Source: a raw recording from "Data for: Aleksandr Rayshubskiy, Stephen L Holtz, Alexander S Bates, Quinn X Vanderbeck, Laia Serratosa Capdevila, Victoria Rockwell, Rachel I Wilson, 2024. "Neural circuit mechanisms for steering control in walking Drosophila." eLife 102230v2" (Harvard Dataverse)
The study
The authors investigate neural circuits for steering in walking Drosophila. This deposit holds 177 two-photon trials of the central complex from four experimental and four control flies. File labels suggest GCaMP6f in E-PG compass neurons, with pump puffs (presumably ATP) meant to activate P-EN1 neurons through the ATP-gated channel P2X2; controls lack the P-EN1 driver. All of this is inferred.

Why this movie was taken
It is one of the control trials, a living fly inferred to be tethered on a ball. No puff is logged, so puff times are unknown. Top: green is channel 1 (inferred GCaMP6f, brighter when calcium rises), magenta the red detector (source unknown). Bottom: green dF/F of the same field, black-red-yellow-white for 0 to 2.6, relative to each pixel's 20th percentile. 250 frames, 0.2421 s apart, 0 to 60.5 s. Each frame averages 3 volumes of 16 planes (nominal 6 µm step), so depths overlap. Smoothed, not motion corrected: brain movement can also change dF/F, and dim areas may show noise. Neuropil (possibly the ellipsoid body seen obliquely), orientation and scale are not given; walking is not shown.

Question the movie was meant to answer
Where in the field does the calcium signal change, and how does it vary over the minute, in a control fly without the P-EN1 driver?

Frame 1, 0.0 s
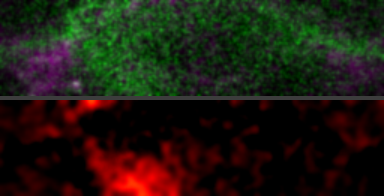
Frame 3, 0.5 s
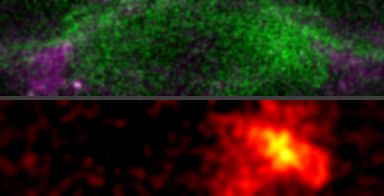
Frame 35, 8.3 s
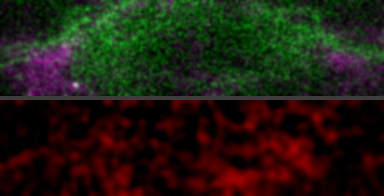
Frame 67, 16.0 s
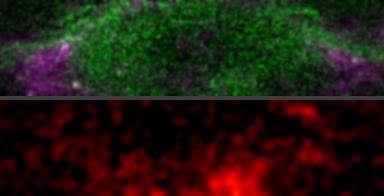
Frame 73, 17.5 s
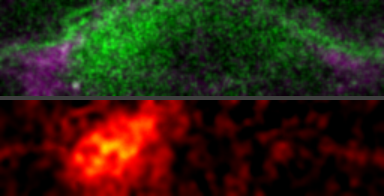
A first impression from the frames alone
Shoulder bundles follow the side of the bump, which simple E-PG gall wiring does not predict. Frames: with a lateral bump, the bundle on the same side brightens while the other stays near baseline (side B at 1.7 s; side A at 17.5, 25.8, 39.6 and 60.5 s). Both bundles brighten when the bump is at the far margin near the midline (36.2, 52.2, 53.5 s). During some strong side A bumps (45.4, 58.6 s) the side B bundle also brightens weakly, but the strong side B bump at 1.7 s leaves the side A bundle dark. Known anatomy: E-PGs from the two bridge halves alternate around the ring and send axons to opposite galls, so a bump spanning several wedges should recruit both sides at almost any angle. Inference: the bundle may carry fibres sorted by ring side before they cross, belong to other labelled cells, or contain scattered bump light. This would qualify the notes' gall-axon reading.

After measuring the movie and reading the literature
Compass side-fibres do not simply follow bump side
In one fly, the left fibre bundle beside the brain's compass ring lit up only when the left of the ring was active, but the right bundle also lit up more for the left than for the right, so the idea that each bundle mirrors its own side fails in this fly.

First, the limits. The movie is a projection of 16 planes, so single axons could not be traced, and the clear evidence comes from four trials of one control fly.

The movie shows the activity bump of E-PG compass neurons moving round the ellipsoid body, with a fibre bundle leaving at each shoulder. The first reader proposed that each bundle follows bumps on its own side, which alternating E-PG wiring would not predict.

The left half holds. With the same bump-strength window for both sides, the left bundle brightened in 29 of 29 left events and 0 of 15 right events. The response to left bumps peaks on the fibre and fades within 12-14 px, and movement is subpixel in this movie.

The right half does not hold. The right bundle brightened in 26 of 29 left events but only 3 of 15 right events. At 17.5 and 25.8 s, listed as one-sided, it had risen by 0.34 and 0.47. The bright right bundle at 1.7 s is one of few such events.

Some measurements favour the reader. During right bumps the right bundle still rises slightly (0.13) while the left does not (0.01), and it was the brighter of the two in 9 of 11 right events. In experimental fly 22 the right bundle follows the right ring, although so does the background beside it; in fly 19 both bundles follow the left ring. Scatter is thus not excluded in those two flies.

So strict sorting by ring side is not supported, yet simple wiring does not describe the data fully either. The connectome paper describes wedges projecting alternately to the two bridge halves, with each gall served by one half. That fits a bundle responding to the far side of the ring. It does not by itself explain why the left bundle ignores right bumps. I favour uneven sampling: a few bright or well-focused axons from left wedges dominate what is visible. The left ring is brighter at rest, and upper-left bumps (90-150 deg) are larger than right ones (0-60 deg) in absolute terms: 0.31-0.45 against 0.18-0.20 in this movie. Averaging over depth could create such inequality. This cause is untested, as is the identity of the fibres. Partial ordering of strands remains possible: the lower left strand leans towards right bumps, but not significantly.

The source passages I read analyse bump position only. Gall calcium imaging exists; I found no bundle tuning to bump angle in the passages read. Plane-resolved recordings with sparse labelling in several flies would decide. Interest is low.

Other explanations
(1) Whole bundles sorted by ring side. For: left bundle; same-side bundle relatively brighter in 9 of 11 right and 24 of 24 left events; right bundle of fly 22. Against: right bundle prefers left bumps in 4 of 4 fly 02 trials and in fly 19. About 6%.
(2) Partial ordering: some strands carry one ring sector. For: the lower left strand does not follow left bumps (r -0.28, -0.21, -0.29) and leans to right ones (0.28, 0.33, 0.43). Against: its right-bump coefficients are not significant (p 0.24, 0.08, 0.07). About 15%.
(3) Scattered or overlapping bump light. For: the flank follows the ring in fly 22 (0.75) and fly 19 (0.66); an off-ridge left ROI in trial 12 has a small right-bump coefficient (0.07, p<0.005). Against, in fly 02: response peaks on the ridge and falls to about 0 by 12-14 px for left bumps, the other off-ridge ROIs are not significant, and the right bundle responds to the far-side bump. About 8% as main cause in fly 02.
(4) Other labelled cells. For: identity not visible. Against: ring activity predicts the traces (r 0.69-0.95), though this does not exclude other heading-tuned cells. About 9%.
(5) Movement: subpixel in this movie. About 1%. Unassigned about 6%.

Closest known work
Nearest: PMC9477501 (Hulse et al. 2021 connectome; opened). EB wedges project alternately to the right or left bridge, offset 22.5 deg; galls are selectively innervated by the left- or right-bridge population; odd/even wedges go to different gall compartments. Same: a broad bump should recruit both sides, as left bumps do here. Differs: anatomy only; it does not explain the left bundle's silence during right bumps.
PMC5440168 (Turner-Evans et al. 2017; opened): EB bump imaging, and E-PG calcium in the gall of dissected brains during P-EN activation. Differs: no gall tuning to bump angle in the passages read.
PMC6283239 (Wolff & Rubin 2018; opened): nomenclature of gall-projecting cells; anatomy.
PMC12279373 (source; opened): EB bump only.
Left as new: only the functional angle preference of the visible side bundles in one fly, of untested cause.

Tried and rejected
Scatter as the sole cause in fly 02: disfavoured by the ridge profile and off-ridge ROIs, with one exception (trial 12 pseudo-L); not excluded in flies 19 and 22. Movement: subpixel in this movie; trial 9 shifts reach 3.2 px and were corrected. Saturation 0.02% of green pixels; no repeated frames. Amplitude alone as the cause of the left bundle's tuning: rejected (0 of 15 v 29 of 29 at the same dF/F). My first event comparison used unequal thresholds and was replaced by; the result held. Lower-strand tuning to right bumps: not significant. Projection: each frame averages 3 volumes of 16 planes and is smoothed, so axons at different depths merge or are lost; this could produce the unequal bundle tuning, and could not be tested. It could not easily make a left-bump signal along the far right fibre.

